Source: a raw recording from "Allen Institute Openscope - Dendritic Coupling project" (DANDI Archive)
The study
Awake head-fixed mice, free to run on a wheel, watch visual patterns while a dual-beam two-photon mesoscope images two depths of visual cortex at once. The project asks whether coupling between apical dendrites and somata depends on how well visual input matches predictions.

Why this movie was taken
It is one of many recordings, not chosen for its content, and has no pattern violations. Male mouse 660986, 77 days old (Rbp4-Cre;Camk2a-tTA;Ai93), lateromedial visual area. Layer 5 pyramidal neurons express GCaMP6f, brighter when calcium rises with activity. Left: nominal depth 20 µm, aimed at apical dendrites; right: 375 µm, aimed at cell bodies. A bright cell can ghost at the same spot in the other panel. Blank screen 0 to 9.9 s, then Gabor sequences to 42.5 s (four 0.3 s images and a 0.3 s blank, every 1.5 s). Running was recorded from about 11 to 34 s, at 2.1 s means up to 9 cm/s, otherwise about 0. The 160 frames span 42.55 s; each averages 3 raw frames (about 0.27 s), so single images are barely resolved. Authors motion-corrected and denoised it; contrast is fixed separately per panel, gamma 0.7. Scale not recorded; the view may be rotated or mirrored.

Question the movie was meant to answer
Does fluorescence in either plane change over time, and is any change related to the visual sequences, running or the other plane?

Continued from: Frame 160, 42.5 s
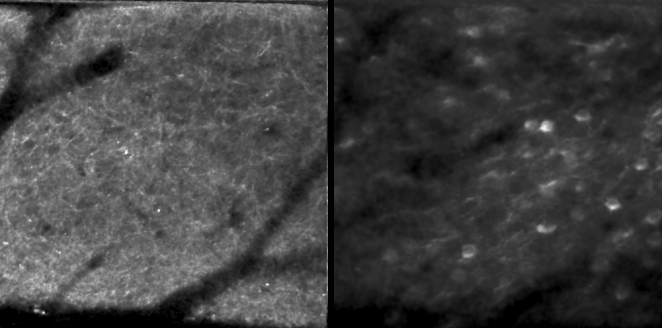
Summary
Layer 5 pyramidal neurons carry signals between deep somata and superficial tufts; here GCaMP6f reports their calcium. During the blank screen, single somata and superficial processes fired asynchronously, as when two somata flared near 4.5 s. The first Gabor sequence brought a diffuse rise in both planes, peaking at 10.4 s about a third above the blank level superficially, before running was recorded. Waves then followed at about 12.3, 13.6, 15.3 and 17.9 s. Most superficial processes went dark within about a second, while somata held calcium longer. By 16.1 s the superficial plane was nearly quiet, yet the pair's brighter cell was saturated and the lower neuron still lit.

Activity was sparser from about 19 to 25 s, with small waves at 20.9 and 22.7 s; the cup-shaped soma fired strongly at 19.8 s. Waves continued at 26.8, 28.4, 30.2, 31.6 and 33.5 s. Events went on after running stopped, including a soma at 35.9 s and superficial branches at 38.0 s, but were small, and the sequence from 38.4 s evoked almost nothing. Most waves engaged different processes, though some sets recurred.

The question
Yes for the visual sequences; only partly for running and the other plane. Fluorescence clearly changes in both planes: compare 0.0, 12.0 and 16.1 s. Averaged over the sequences, both planes brighten and dim at the 1.5 s cycle, peaking about 0.75 s after onset, and much less at other periods tested. Size is not fixed: the first four responses were largest, the fifth (16.3 s) and tenth (24.4 s) weak, and isolated events preceded all stimuli.

Running is not needed for the onset rise, which began near 10 s, or for the events of 34.5 to 38.0 s. However, superficial waves after running were less than a third of the area of those between 26 and 34 s, so arousal may scale them; adaptation could also contribute. Other recordings of the dataset agree in part: the first sequence brightened both planes in this mouse while it ran throughout and in one still mouse, but not in another still mouse. Visual stimulation and running also raise layer 5 tuft calcium in V1 [PMC6974354].

The planes brighten in the same cycles, yet no soma–tuft pair is established. Some of the shared diffuse rise may be bleed or out-of-focus light, and superficial patches over bright somata, as at 16.1 s, follow those somata closely and are probably ghosts.

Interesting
1. Four separated, thick superficial segments lit together at 11.8 s and again at 17.9 s, and another set beside the upper vessel at 0.0 and 13.6 s. Repeated joint activity favours branches of one tuft in each set; in V1, tuft events are mostly widespread across the tuft [PMC6974354]. The boxy upper soma was bright at 0.0 and 13.6 s too, but its weaker events at 18.2 and 21.7 s left the second set dark. Loss of weaker events toward the tuft would fit, since tufts show about 60% of somatic transients [PMC6974354], but so would two unrelated cells. Confidence is moderate for each set, low for the pair. Sparse labelling traced from tuft to soma would test it.

2. The pair's brighter cell looked saturated from about 13.6 s until about 25 s, apart from partial dips, while its neighbour stayed nearly steady. Its unclipped ghost rose and fell near 13.9, 15.3, 18.2 and 21.1 s, and the cell fired again at 42.0 s. It therefore probably fired repeatedly, mostly 0.6 to 1 s into a sequence, rather than continuously. Unclipped traces and cell-attached recording would test this.

3. One straight superficial thread lit at least seven times, at 13.1, 14.2, 19.3, 20.9, 26.8, 33.5 and 40.1 s, at differing phases of the cycle. It could be a frequently active dendrite or a labelled axon. Confidence is high that it is one process, low for its type. Repeating identical sequences with and without running, with blank controls and a traced stack, would separate visual drive from its own activity.

